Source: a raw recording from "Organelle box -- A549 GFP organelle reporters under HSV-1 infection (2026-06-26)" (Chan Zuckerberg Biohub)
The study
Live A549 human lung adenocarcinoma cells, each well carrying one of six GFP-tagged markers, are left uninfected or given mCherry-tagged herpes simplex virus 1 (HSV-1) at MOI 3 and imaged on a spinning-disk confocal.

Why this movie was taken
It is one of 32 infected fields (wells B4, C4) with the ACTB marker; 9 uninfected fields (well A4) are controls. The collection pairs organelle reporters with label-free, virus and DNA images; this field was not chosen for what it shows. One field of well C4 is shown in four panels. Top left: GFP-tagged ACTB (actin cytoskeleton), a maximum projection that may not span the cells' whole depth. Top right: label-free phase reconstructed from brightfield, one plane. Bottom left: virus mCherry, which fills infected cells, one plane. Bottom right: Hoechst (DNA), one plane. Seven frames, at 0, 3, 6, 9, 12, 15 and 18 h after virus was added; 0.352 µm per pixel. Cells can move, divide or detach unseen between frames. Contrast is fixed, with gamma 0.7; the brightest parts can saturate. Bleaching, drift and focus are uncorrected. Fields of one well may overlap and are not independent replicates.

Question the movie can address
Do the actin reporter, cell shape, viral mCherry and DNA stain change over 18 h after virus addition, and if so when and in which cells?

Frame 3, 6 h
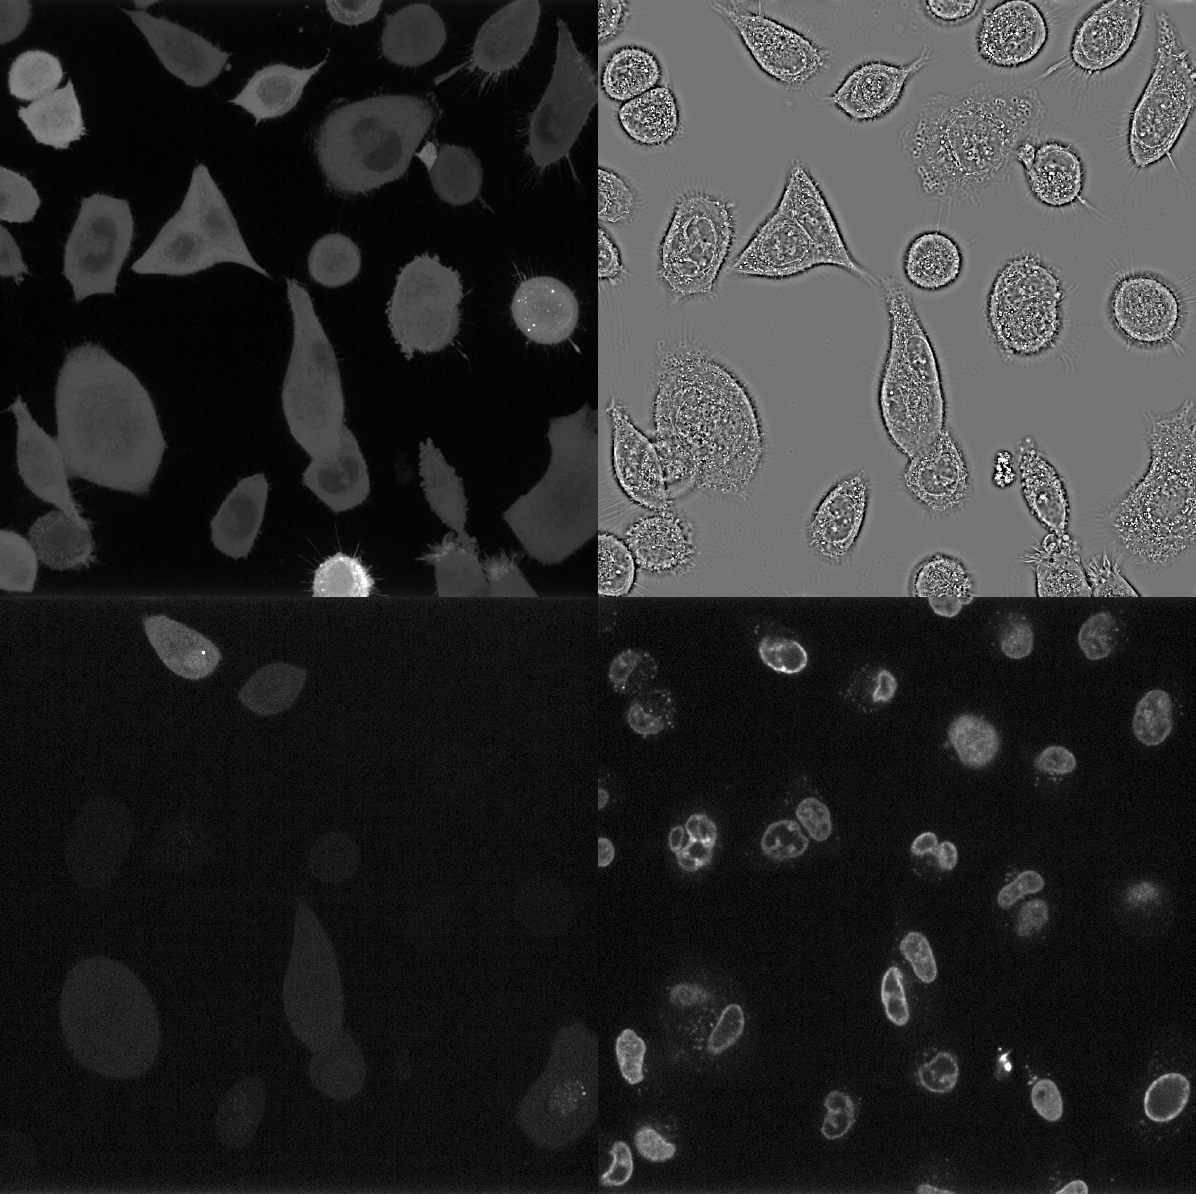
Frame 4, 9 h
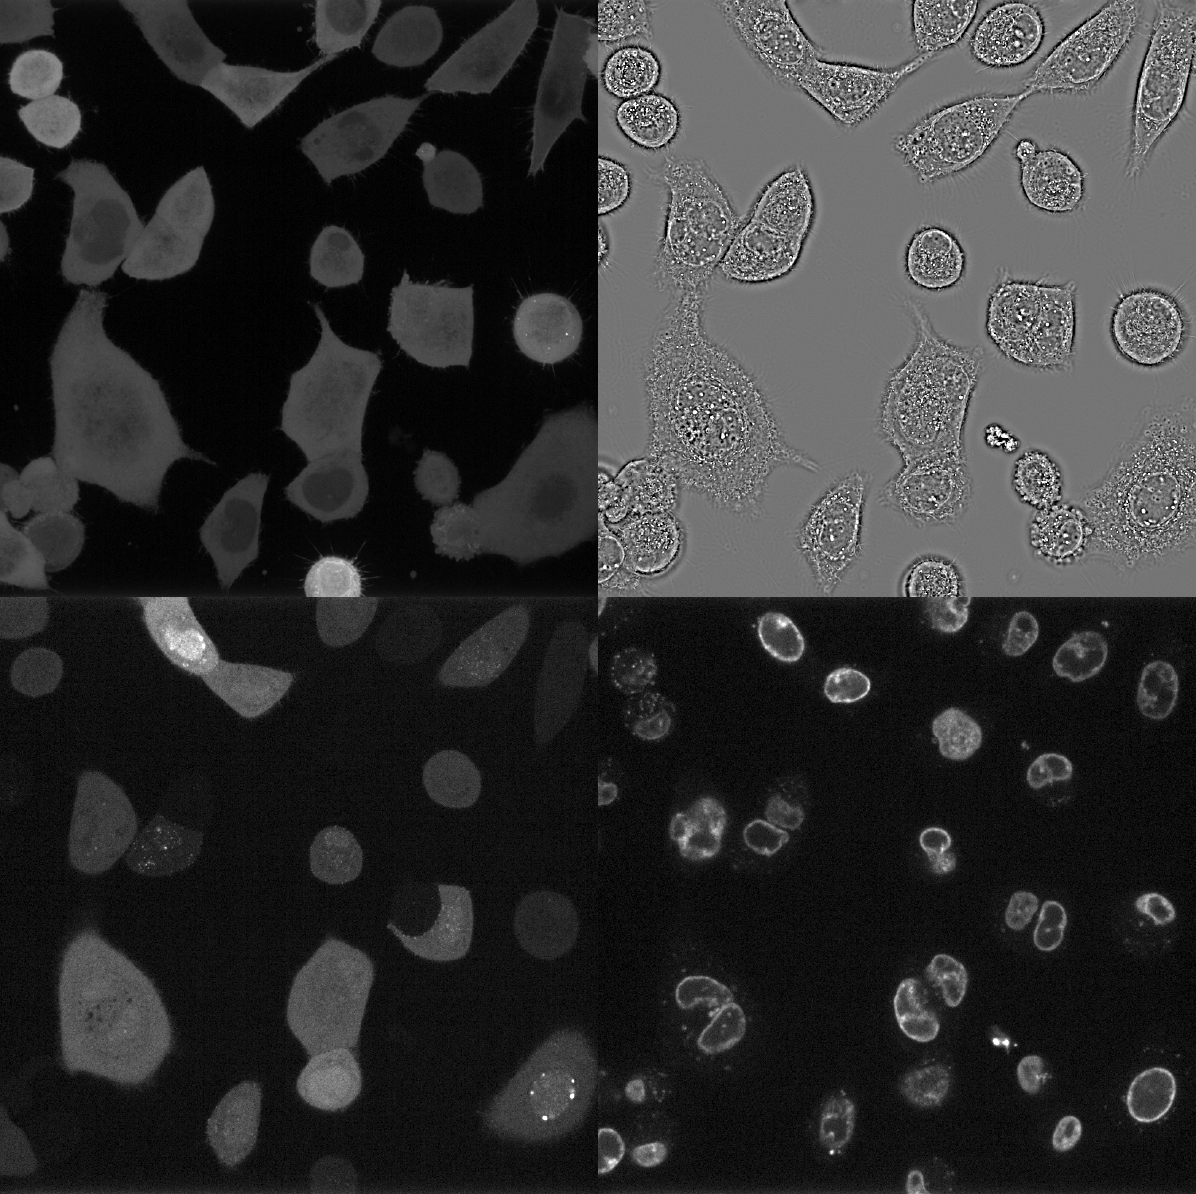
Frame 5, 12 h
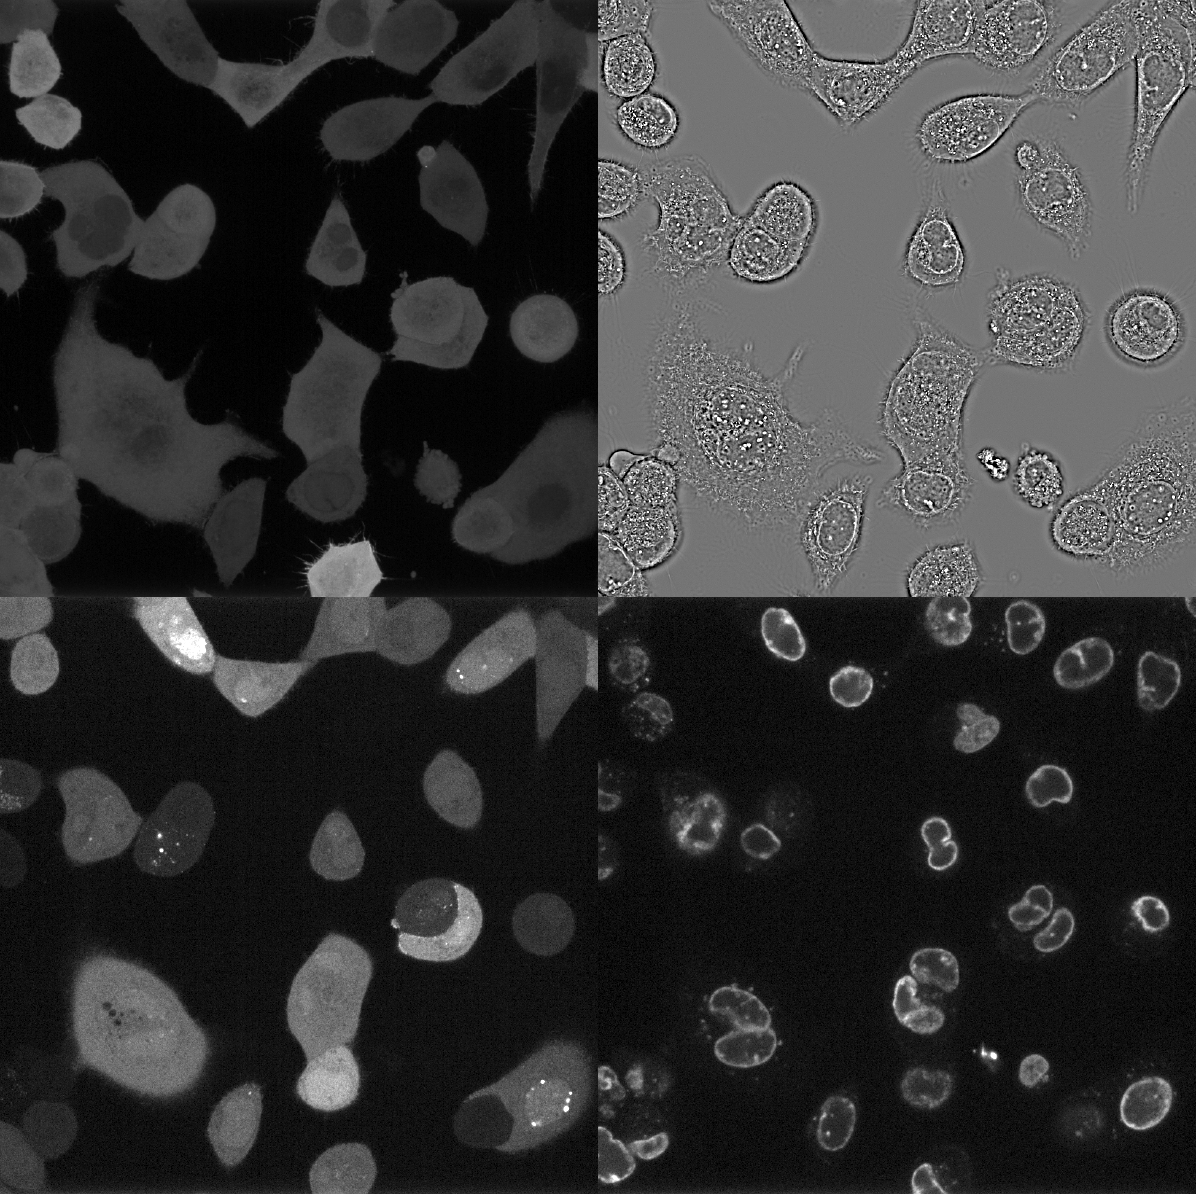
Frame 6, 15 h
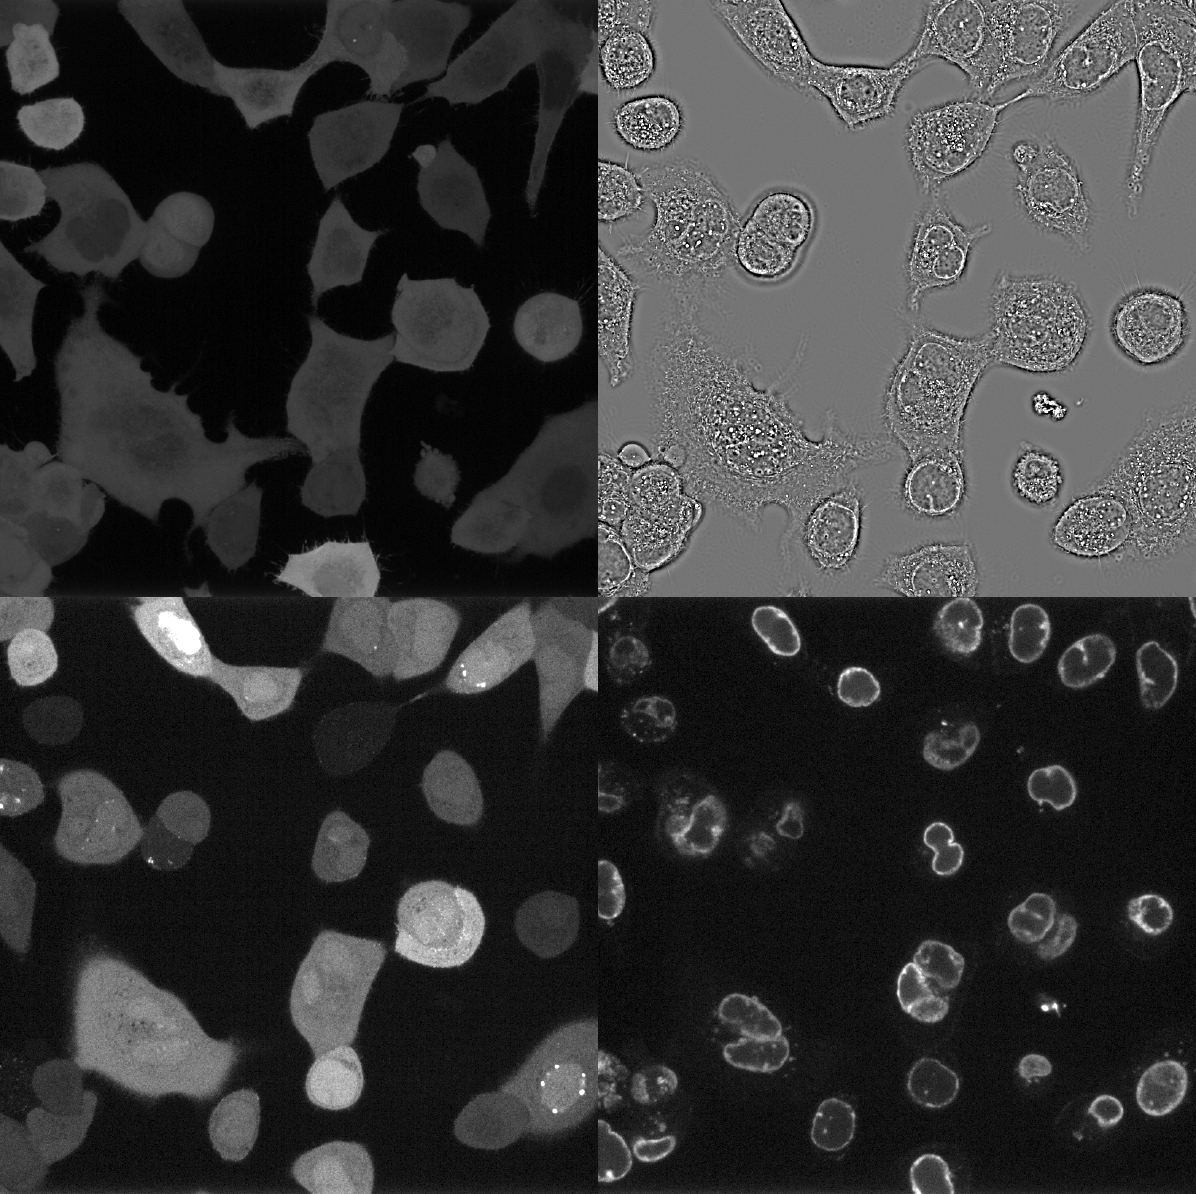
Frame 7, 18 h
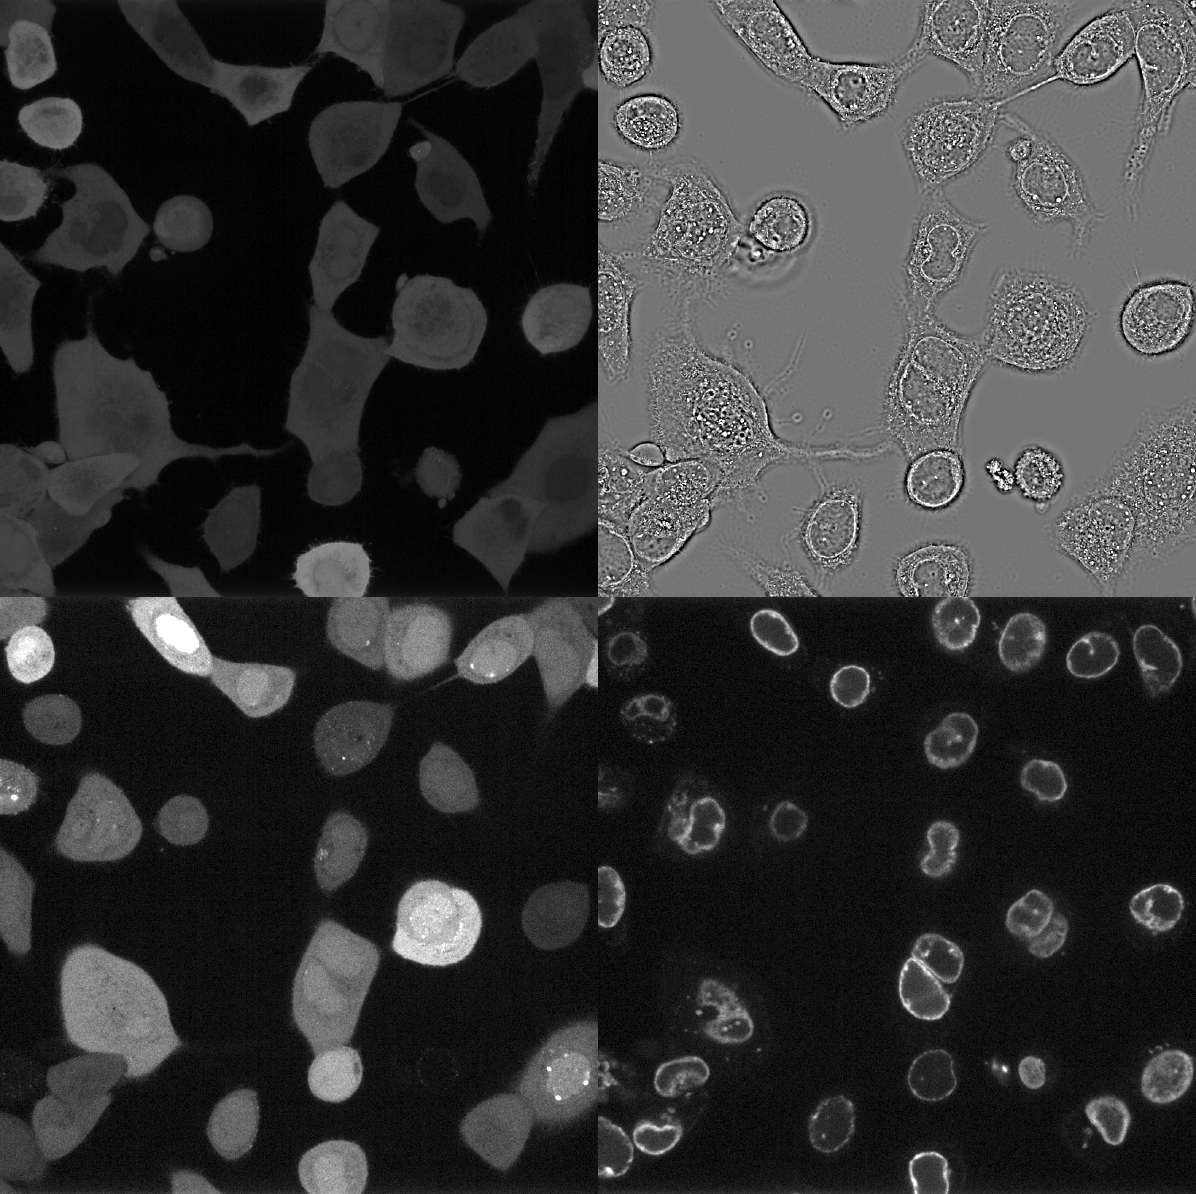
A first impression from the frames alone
An enclosed cell goes from nearly dark to almost its host's mCherry level in about 3 h. Seen: at 9 h mCherry stops sharply at the inner cell; at 12 h the inner cell is dim with small spots and the crescent has a bright beaded tip; at 15 h it is nearly as bright as the crescent, with a boundary still visible. This looks like one of the steepest rises in the field. Inference: a late synchronised infection at very high local dose, transfer of mCherry through a small opening, or a rise in signal from the crescent above or below the focal plane.

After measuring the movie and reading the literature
A nested infected cell lights up late
In one pair of touching cells, a round cell cupped by an already infected neighbour turned red about three hours later and unusually fast; it most likely made the red protein itself, but leakage or stray light from the neighbour could have added some.

First, the limits. This is one pair in one field, and the decisive tests (an mCherry z-stack, bleaching across the boundary, faster imaging, a replication marker) cannot be run on these data. The rise is seen; its cause is inferred.

The rise is real. By 9 h a crescent-shaped cell full of viral mCherry cups a nearly dark, rounded partner. After linearising the display, the partner's cytoplasm reads about 12, 100, 400 and 520 at 9, 12, 15 and 18 h, against about 165, 430, 590 and 727 in the crescent, without saturation. The cytoplasmic ratio is 0.68 at 15 h, so "almost the host's level" is generous. The nuclear step of +387 ranks first of 633 matched steps in four infected fields; the crescent's +290 ranks fifth.

Own expression with a later start is the best explanation, about 70%. The inner curve resembles the crescent's one frame later. mCherry steps at the inner cell's own nuclear rim, and the cell's DNA takes on the hollow pattern typical of infection. The crescent keeps brightening while the pair's in-plane total nearly doubles. Lags of 3 h or more separate 18 of 28 close pairs, and 8 of 9 comparably fast steps have no bright matched neighbour.

Several measurements weaken this. The DNA change is not shown to come before mCherry, since both change between 9 and 12 h. The same DNA score appears in 7 of 136 uninfected measurements and does not predict a larger next step. This pair is also the one fast step of nine that does have a bright matched neighbour.

Single-plane imaging could have produced part of the jump. The actin projection shows that the cells overlap in depth, and the crescent's nucleus becomes a grazing section at 15 h, exactly when the jump happens. A sharp outer edge and the contrast at the inner nucleus argue against this as the whole cause. A maximum projection applies to actin only, not mCherry. Gamma exaggerates the closeness of the two cells; linearising removes that. Three-hour sampling may hide a slower or more abrupt course.

Transfer through an opening is not needed, because the boundary step persists and the crescent does not dim, but a small leak is not excluded.

Cupped or abutting dark cells appear in all three other infected movies opened, yet only 2 of 18 dark-beside-bright intervals catch up by half, the other much dimmer. The uninfected movie shows no mCherry.

The nearest opened paper, PMC5671993, already reports onset differences above 3 h between HSV-1 infected cells; PMC5676043 reports wide lag and slope. What remains is one extreme example of known heterogeneity, with an untested mechanism.

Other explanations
1. Transfer of mCherry through an opening or partial fusion: about 10% as main cause.
For: contact, bright tip at 12 h, ratio 0.23 to 0.68, only fast step of 9 with a bright matched neighbour. Against: boundary step persists at 18 h (0.72); crescent does not fall; pair total rises. A leak hidden by continued synthesis is not excluded; the crescent's own gain slows from about 265 to 160 per 3 h, which fits either a leak or ordinary slowing.

2. Crescent light from above or below the plane: about 15% as main cause, plausible as a contribution.
For: the GFP contact arc lies outside the mCherry boundary, so the cells overlap in depth; the crescent nucleus becomes a grazing section at 15 h (rim 2.52 to 1.37), so geometry or focus changed in the very interval of the jump. Against: neighbour contribution at most 7% at 9 h and 24% at 12 h; sharp inner outer edge at 15 h (3.5 px versus 2.5); contrast follows the inner nucleus.

3. Late high-dose spread from the crescent, a sub-case of own expression: about 15%. Little time is available, since the crescent was near background at 6 h and the inner cell positive at 12 h. Not tested.

4. Display or other artefact creating the whole rise: under 5%.

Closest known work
Nearest: PMC5671993 (opened by passages). Live HSV-1 with mCherry-NLS and Hoechst tracking in Vero cells, MOI 5; onset differs by more than 3 h between cells. Same: the lag. Differs: cell type, nuclear reporter; passages read do not treat enclosed or touching pairs. Left as new: only one striking example, an enclosed cell with a very steep late rise, mechanism untested.

PMC5676043 (opened by passages): HSV-1-CFP; lag 5 +/- 1.7 h, slope CV 0.74. Same: broad lag and slope. Differs: enclosed pairs not addressed in passages read.

PMC5161387 (opened by passages): mCherry correlates with number of replicating genomes; early-bright cells mostly stay bright. Offers a reason for steep slopes; a late-then-bright cell would be an exception.

PMC7948757 (opened by passages): different infection stages coexist among cells.

PMC6832731, PMC5378911 (search abstracts only): chromatin marginalisation in HSV-1 infection.

Searches for HSV-1 cell-in-cell and fusion-pore transfer gave no matching case; weak evidence of absence.

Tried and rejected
- Withdrawn: the claim that the inner nucleus was remodelled before its mCherry rise. Both change within 9-12 h, and the rim index fails as a predictor of step size. The one positive rim result (start <10: median step 39.8 versus 5.5, n = 15 and 155, p = 0.01) is uncorrected and does not apply at the inner cell's 12 h level.
- Rim index false positives: 7 of 136 uninfected measurements >=1.72; it is also focus-dependent, and steps from one cell are not independent.
- Neighbourhood lags: close pairs are not clearly more synchronous than distant ones (18/28 versus 930/1288 with >=3 h lag), so a sister-cell explanation gains no support.
- Isolated-cell comparison underpowered: 16 positive steps isolated in both frames, maximum 245, below this cell's 387; the +366 step is isolated only at its first frame.
- Inner edge widths at 9 h (20.8 px) and 12 h (7.8 px) are unreliable (dim cell, rays crossing the crescent tail).
- The last part of a check failed with a coding error; pair totals at 0-6 h are thresholded noise.
- Tracking drops many nuclei, so ranks cover matched steps only.

